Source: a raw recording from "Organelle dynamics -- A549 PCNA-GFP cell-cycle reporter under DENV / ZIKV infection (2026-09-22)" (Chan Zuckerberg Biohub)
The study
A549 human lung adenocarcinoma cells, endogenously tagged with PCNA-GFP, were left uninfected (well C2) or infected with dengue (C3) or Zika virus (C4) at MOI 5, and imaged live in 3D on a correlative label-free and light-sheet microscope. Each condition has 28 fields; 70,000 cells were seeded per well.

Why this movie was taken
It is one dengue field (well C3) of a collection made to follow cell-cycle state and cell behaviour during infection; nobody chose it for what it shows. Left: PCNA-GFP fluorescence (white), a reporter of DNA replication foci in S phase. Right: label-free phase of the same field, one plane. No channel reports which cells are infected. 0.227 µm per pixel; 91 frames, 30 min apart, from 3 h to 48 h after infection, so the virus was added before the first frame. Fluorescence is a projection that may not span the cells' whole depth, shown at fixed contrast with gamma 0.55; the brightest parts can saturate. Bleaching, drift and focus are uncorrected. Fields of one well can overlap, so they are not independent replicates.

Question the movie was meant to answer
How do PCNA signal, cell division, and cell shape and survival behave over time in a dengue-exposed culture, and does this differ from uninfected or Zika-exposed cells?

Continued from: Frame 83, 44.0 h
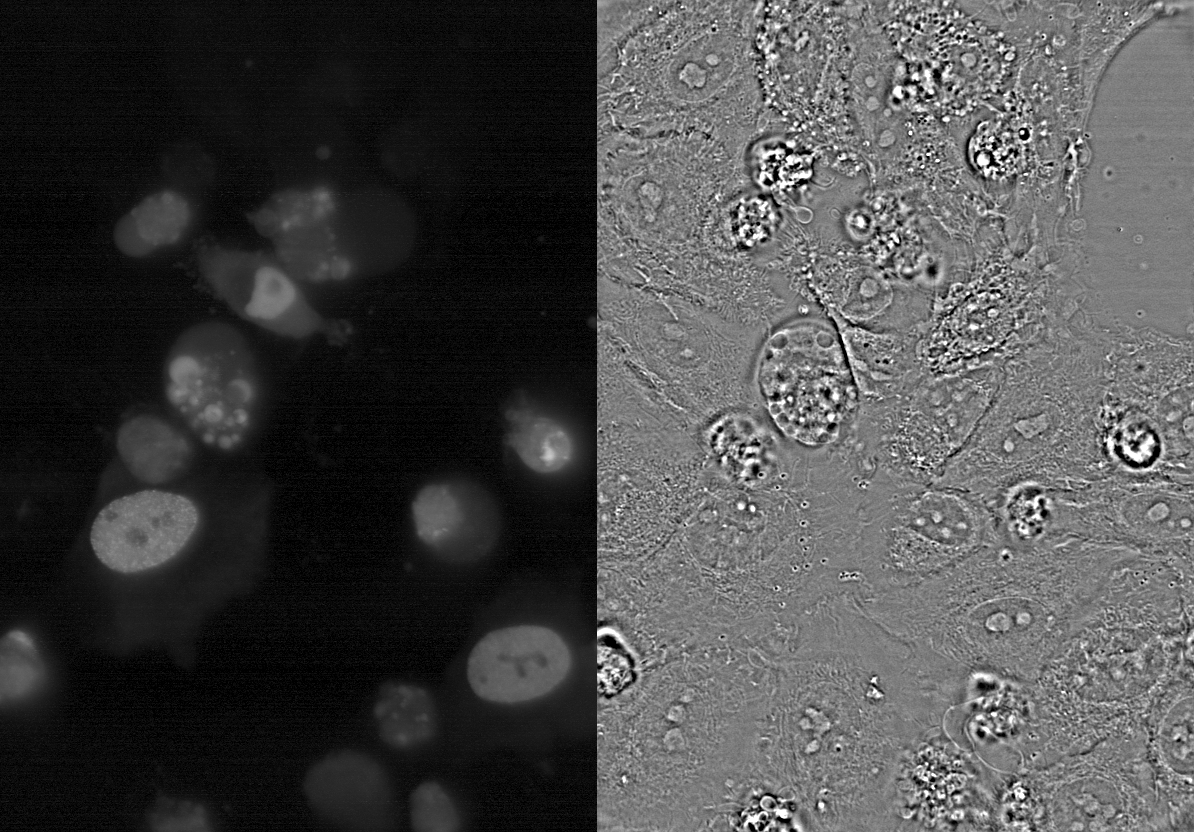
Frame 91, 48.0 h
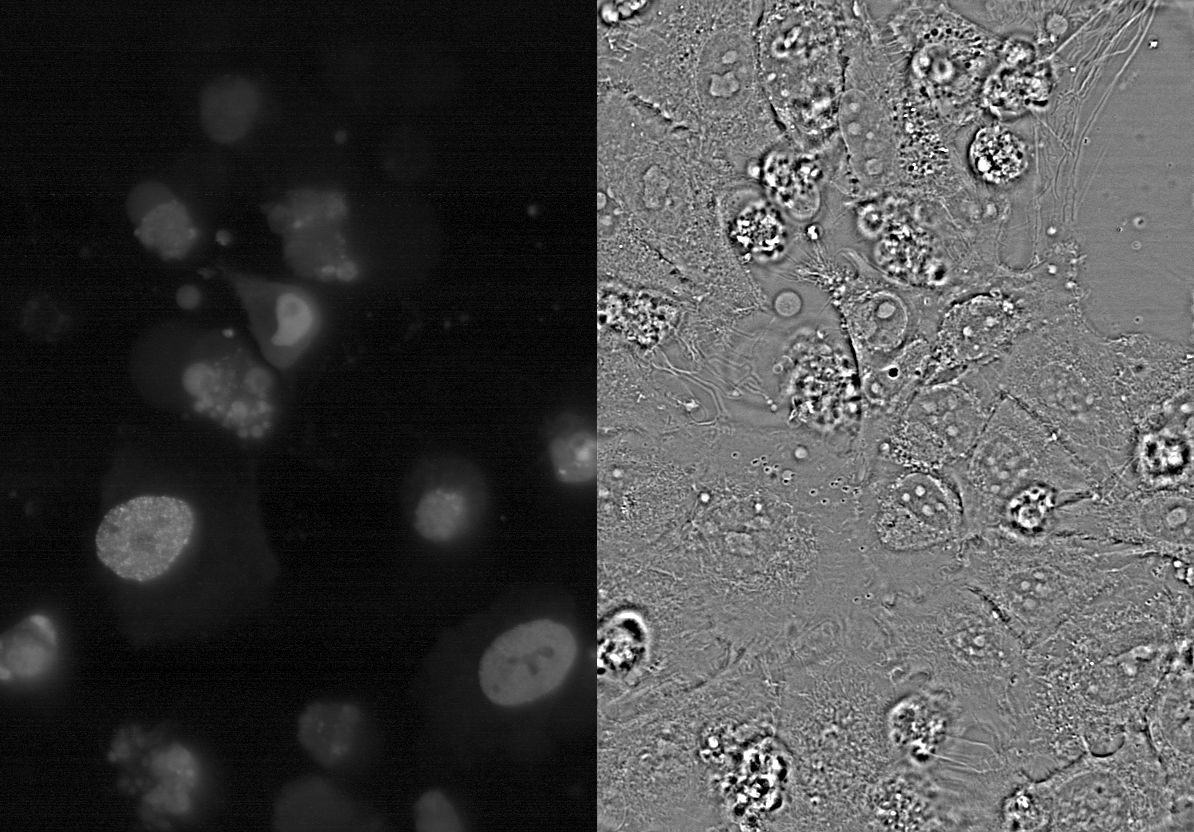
The culture ends split between ongoing proliferation and death. Two reporter-negative cells right of centre contract onto retraction fibres, one at 46.0 h and its lower neighbour, with a chromosome plate, at 46.5 h. By 48.0 h each is replaced by a pair of flat, nucleated cells, so these were rapid mitoses. Two other reporter-negative cells die: one at the free upper edge blebs by 44.5 h, and one at the left by 46.0 h, both leaving fibres and staying collapsed, probably by apoptosis.

The nucleus at left that entered S phase at 12.5 h shows sharper PCNA foci at 46–47.5 h but still no coarse late-S clumps, so after 35 h its replication is active yet grossly prolonged. The dead cell above extrudes its swollen envelope into a broad blister whose diffuse PCNA fades, supporting secondary necrosis. The wrinkled central cell vacuolates at 45.5 h, then flattens around an intact nucleus, so its stress was reversible. The surviving daughter of the 24 h division is intact but has not begun S phase, and the lower-right cell, out of S phase since about 22 h, has not divided. These are the only three living PCNA-positive cells left in the field. Whether dengue caused the deaths and delays needs infection markers.

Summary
Cells load PCNA onto DNA as replication clamps in S phase, release it in G2, lose nuclear confinement in mitosis and reimport it in G1. In this dengue-exposed culture, three PCNA-positive cells completed that sequence, dividing by 11.0, 21.5 and 24.0 h. Five of their six presumed daughters then died between 30 and 36 h, and none was seen to start S phase; only one was alive at 48 h. One migrating cell died by 10.0 h, but most deaths began at 27.5–29 h and continued to the end, with blebbing, nuclear fragmentation and then swollen blisters that fit apoptosis followed by secondary necrosis. Three cells died 4–11 h after S phase without dividing, and the large, never-replicating central cell died at 38 h. Reporter-negative cells also died, but others divided, including at 46–48 h. By 48.0 h three living PCNA-positive cells remained: one in S phase since 12.5 h, one undivided since leaving S phase at about 22 h, and one daughter that had not replicated.

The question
Partly answered. Exposure did not block the cycle across the culture: S-phase entry, exit and mitosis continued, and S phases of about 11–16 h match uninfected cells followed in this experiment (about 12–17 h). Two cells fell outside that range, one at 25 h and one unfinished after 35 h. In three uninfected fields, PCNA-positive cells were still dividing late, followed daughters re-entered S phase about 4–20 h after birth, mitosis followed S phase within about 2–8 h, and sampled frames showed no comparable late wave of death. A second dengue field showed dead cells from about 23 h, and one Zika field showed dead cells in later frames. The late death and failed cycling are therefore associated with virus exposure, but infection is unmarked, each condition is one well, few cells were followed, and no dengue–Zika difference was tested.

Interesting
First, late losses fall heavily on PCNA-positive cells: of about fourteen seen, including daughters, eleven died, while reporter-negative neighbours still divided at 46–48 h. Phototoxicity or tag burden alone fits poorly, because PCNA-positive cells in uninfected fields kept dividing under the same imaging; tag-dependent or clonal sensitivity to infection remains possible. Confidence is moderate for the pattern, low for the cause, because reporter-negative deaths were not counted. Compare death rates by reporter status with viral antigen.

Second, two kinds of vacuole should be kept apart. Compact dark vacuoles, as in the top cell that divided at about 20 h, also occur in uninfected cells. Rings of pale, packed vacuoles appeared from 24 h; a similar ring was seen in a Zika field but not in the uninfected frames sampled. Zika can cause massive ER-derived vacuoles and paraptosis-like death [PMC6971992], so an ER origin is plausible here but untested. Both tracked ringed PCNA-positive cells died, whereas some vacuolated reporter-negative cells recovered. ER and lysosome markers with dsRNA or NS1 staining would test it.

Third, cycle failure came at several points: daughters that died without S phase, prolonged S phase, and G2 without division. In dengue-infected A549 cells, CDK2, cyclin B1 and Aurora kinases fall by 28 h, and a G2/M block was proposed [PMC3966871]; that fits the G2 cases but not obviously the others. Track many cells per well, then stain γH2AX, p21, cyclin B1 and viral antigen.

